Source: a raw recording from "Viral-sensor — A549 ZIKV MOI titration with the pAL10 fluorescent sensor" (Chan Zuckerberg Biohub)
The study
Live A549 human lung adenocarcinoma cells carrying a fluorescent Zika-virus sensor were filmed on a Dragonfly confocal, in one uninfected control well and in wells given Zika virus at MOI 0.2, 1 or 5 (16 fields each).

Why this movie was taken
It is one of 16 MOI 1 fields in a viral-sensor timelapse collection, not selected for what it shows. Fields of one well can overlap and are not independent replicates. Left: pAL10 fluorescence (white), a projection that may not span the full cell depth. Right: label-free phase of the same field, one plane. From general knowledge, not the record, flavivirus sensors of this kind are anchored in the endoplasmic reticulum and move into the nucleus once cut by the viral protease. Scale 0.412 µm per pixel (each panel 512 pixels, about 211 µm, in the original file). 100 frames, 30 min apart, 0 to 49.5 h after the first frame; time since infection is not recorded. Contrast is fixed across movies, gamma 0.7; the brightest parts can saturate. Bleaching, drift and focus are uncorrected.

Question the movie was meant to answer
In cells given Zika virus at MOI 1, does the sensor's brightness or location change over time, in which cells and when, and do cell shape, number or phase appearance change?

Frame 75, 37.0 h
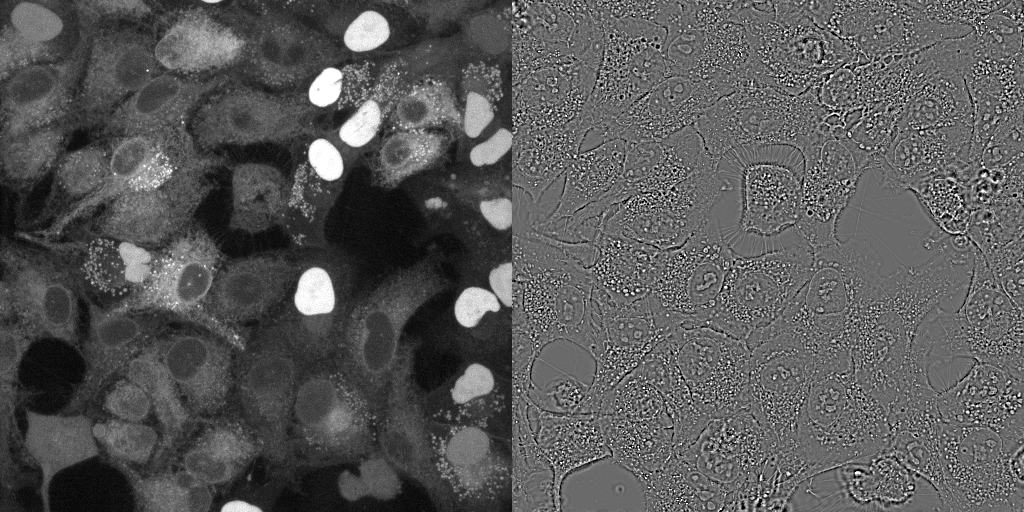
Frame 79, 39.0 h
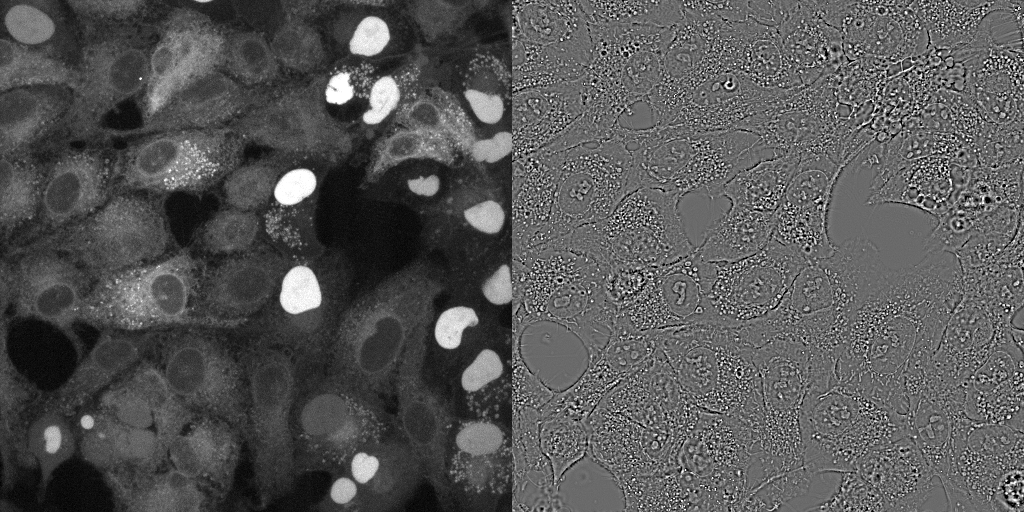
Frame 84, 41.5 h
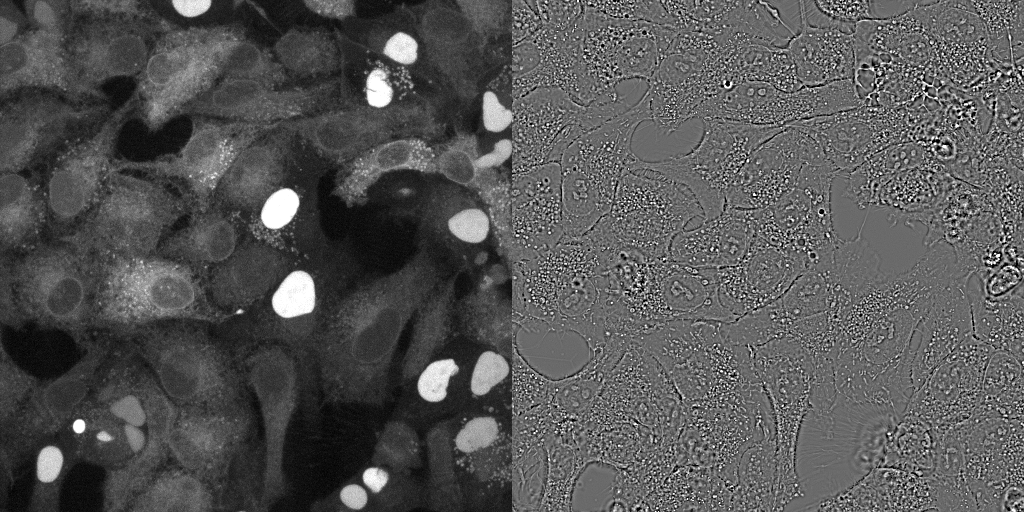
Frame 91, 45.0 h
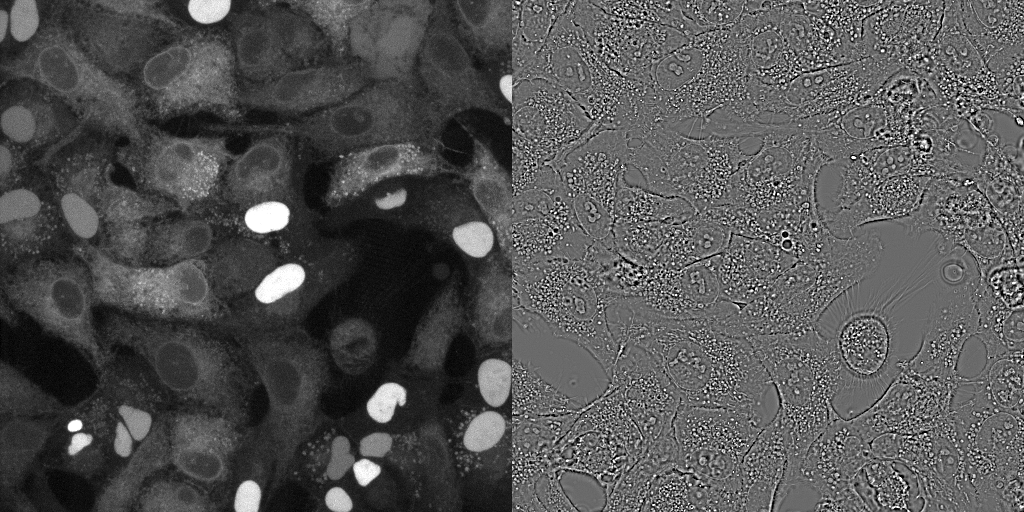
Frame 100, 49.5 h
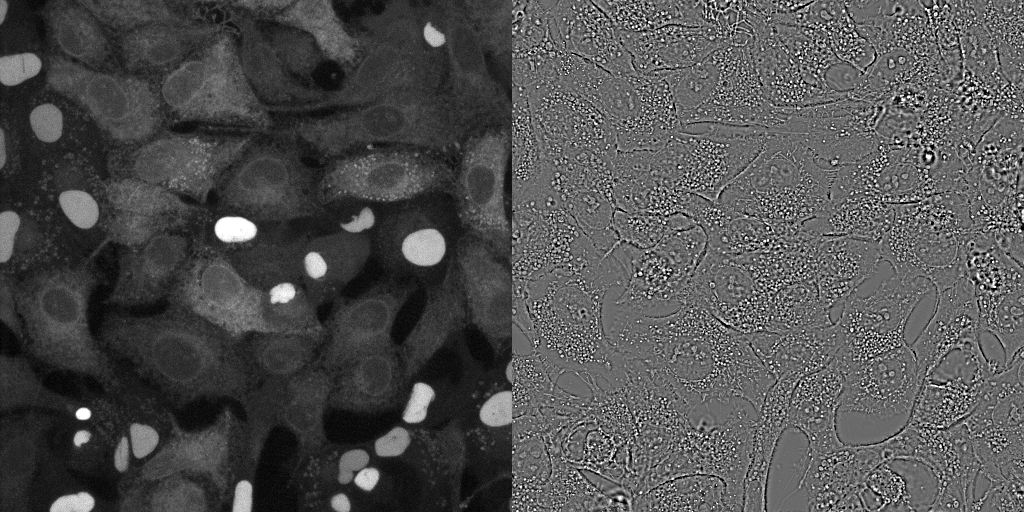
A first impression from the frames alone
A cell with strong viral protease activity breaks down its nucleus, divides and re-imports cleaved sensor into both daughters. Seen: an intensely filled nucleus (45 h) disappears as sensor spreads evenly through the cell (46-46.5 h). Two dim bodies follow (48 h), then two small bright nuclei in darker cytoplasm (49-49.5 h). Established: free nuclear proteins disperse at mitotic envelope breakdown and are re-imported afterwards. Inference: long-lasting protease activity does not block mitosis here, so division may hand infection to daughters with no extracellular step. It also means an endpoint image could misread a dispersed mitotic responder as negative or dead.

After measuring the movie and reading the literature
Some Zika-sensor-positive cells still divide
A cell whose nucleus had been filled with the cleaved Zika sensor for about 20 hours lost its nucleus, became two cells and refilled two equal nuclei; of eight such nuclear losses examined in one well, five ended in two refilled nuclei, two went wrong and one could not be followed.

Not tested, and not testable here: chromosome segregation, ongoing protease activity and infection of daughters. There is no chromatin, tubulin, NS3 or dsRNA marker.

The event itself is real. A nucleus filled with sensor, followed back to about 25.5 h, is intact at 45.5 h. By 46 h the fluorescence fills the cell evenly. One body persists to 47.5 h, two are present at 48 h, and each contains a bright nucleus from 48.5 h. At the last frame the two nuclei hold nearly equal sensor (68,675 and 71,325 units) in nearly equal areas, together about 70% of the mother's last unsaturated value and rising. Only about half of the signal was measured while dispersed, which thin cytoplasm and a depth-limited projection could explain. Nothing bright migrated in; drift and repeated frames are excluded. A projection can alter brightness but cannot make one body into two refilled nuclei.

The best reading is open mitosis: the free reporter escapes at envelope breakdown and is imported again in both daughters, as is established for nuclear proteins. Dying responders instead bleb and fragment.

It is not unique. Of eight responder dispersals examined in four MOI 1 fields, five ended in two refilled nuclei, two were faulty and one was unresolved. The fields share one well, so they are not replicates. The control field divides without filled nuclei; the MOI 0.2 field had too few responders to be a strong negative.

The interpretation goes too far. A bright nucleus need not mean active protease, and refilled daughters show inherited reporter, not productive infection. Of three daughter pairs followed, one died within about 6 h and two stayed filled for about 10-12 h. Endpoint misreading is fair but lasts only about 1-4 h per event.

Timing is a lead only. Five of seven resolved responders stayed dispersed at least 1.5 h, against about 0.5-1 h in about eight non-responder divisions, but two of seven overlap, and sampling was by eye and favours long events.

No paper accompanies the record. The nearest paper opened uses a similar reporter in A549 cells and proposes it for mitosis studies (PMC5850402). Zika-linked mitotic faults are known in other, fixed cells (PMC9093132, PMC5303270). In a limited search I found no report of a responder dividing. This is a new case of a known kind.

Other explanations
1. Death with nuclear rupture (about 2%). Against: two spread cells each regain a nucleus. Dying responders bleb and fragment without re-import (other3 frame 83, other2 frames 78 and 85).
2. Rupture and fragmentation of one nucleus in one cell (about 2%). Against: two cell bodies, equal areas and intensities. For: the lower daughter overlies a neighbour and its border is hard to see; small extra bodies do form in main bottom left.
3. One late nucleus is a migrant (about 1%). Against: none nearby in frames 93-97.
4. Focus, projection or excerpting (<1%). A depth-limited projection can change brightness (other3 frames 83-88 show a nucleus fading and returning in place), but it cannot turn one body into two refilled nuclei. Every frame at 30 min was viewed, so no excerpting gap.
5. Mitosis that is prolonged or faulty: compatible with the main explanation. At least 1.5 h dispersed in 5 of 7 resolved responders (main bottom 1.5, other2 1.5, target 2, main bottom left 2, other3 4 h), but 2 of 7 (other5, main dim cell) took about 1 h, overlapping the 0.5-1 h of about five control and three non-responder divisions. By-eye samples, 30 min steps, and long dispersals are easier to find, so not shown.

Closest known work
Nearest: PMC5850402 (opened by keyword). ER-tethered NS4B-NS5 NLS-GFP reporter cut by ZIKV protease, stable A549 lines, live imaging, time from translocation to apoptosis. Same virus, host cell and kind of readout; it suggests using the reporter to study mitosis. None of the passages returned reports a responder dividing; its movies were not seen. Left as new: seeing responders lose and refill nuclei through division, 5 of 8 events in one well.
PMC9093132 (opened by keyword): ZIKV mitotic catastrophe with multilobed nuclei and micronuclei in infected neural progenitors, milder in U-2 OS; fixed cells. Resembles the 2 faulty exits here.
PMC5303270 (opened by keyword): extra centriolar foci and spindle mispositioning; fixed cells, no live timing in the passages returned.
PMC5180086 (abstract only): mitosis abnormalities and apoptosis in infected neural progenitors.
PMC9640912 (opened): dengue protease-cleaved live reporter; no match for mitosis or daughter.

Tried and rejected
Phase-rounding detector for mitoses: mostly picked cell edges and gaps, not used; non-responder divisions were found by eye, so their rate is unknown. Bright-nucleus track ends: mostly tracking losses, but led to the other2 division and several deaths. Smooth-blob detector: mixed in ordinary nuclei. Loss-of-bright-nucleus detector: recovered main 72, 75, 93, other2 68, other3 66 and found other5 75, but missed the dim main division at 83 and gave false or unchecked hits, including one in the control. other5 frame 52 dispersed and vanished under neighbours; counted as unresolved. Bright-object counts in the control are bright ER, judged by eye from a check. Conservation of sensor amount through dispersal was not shown. First script failed on an import.

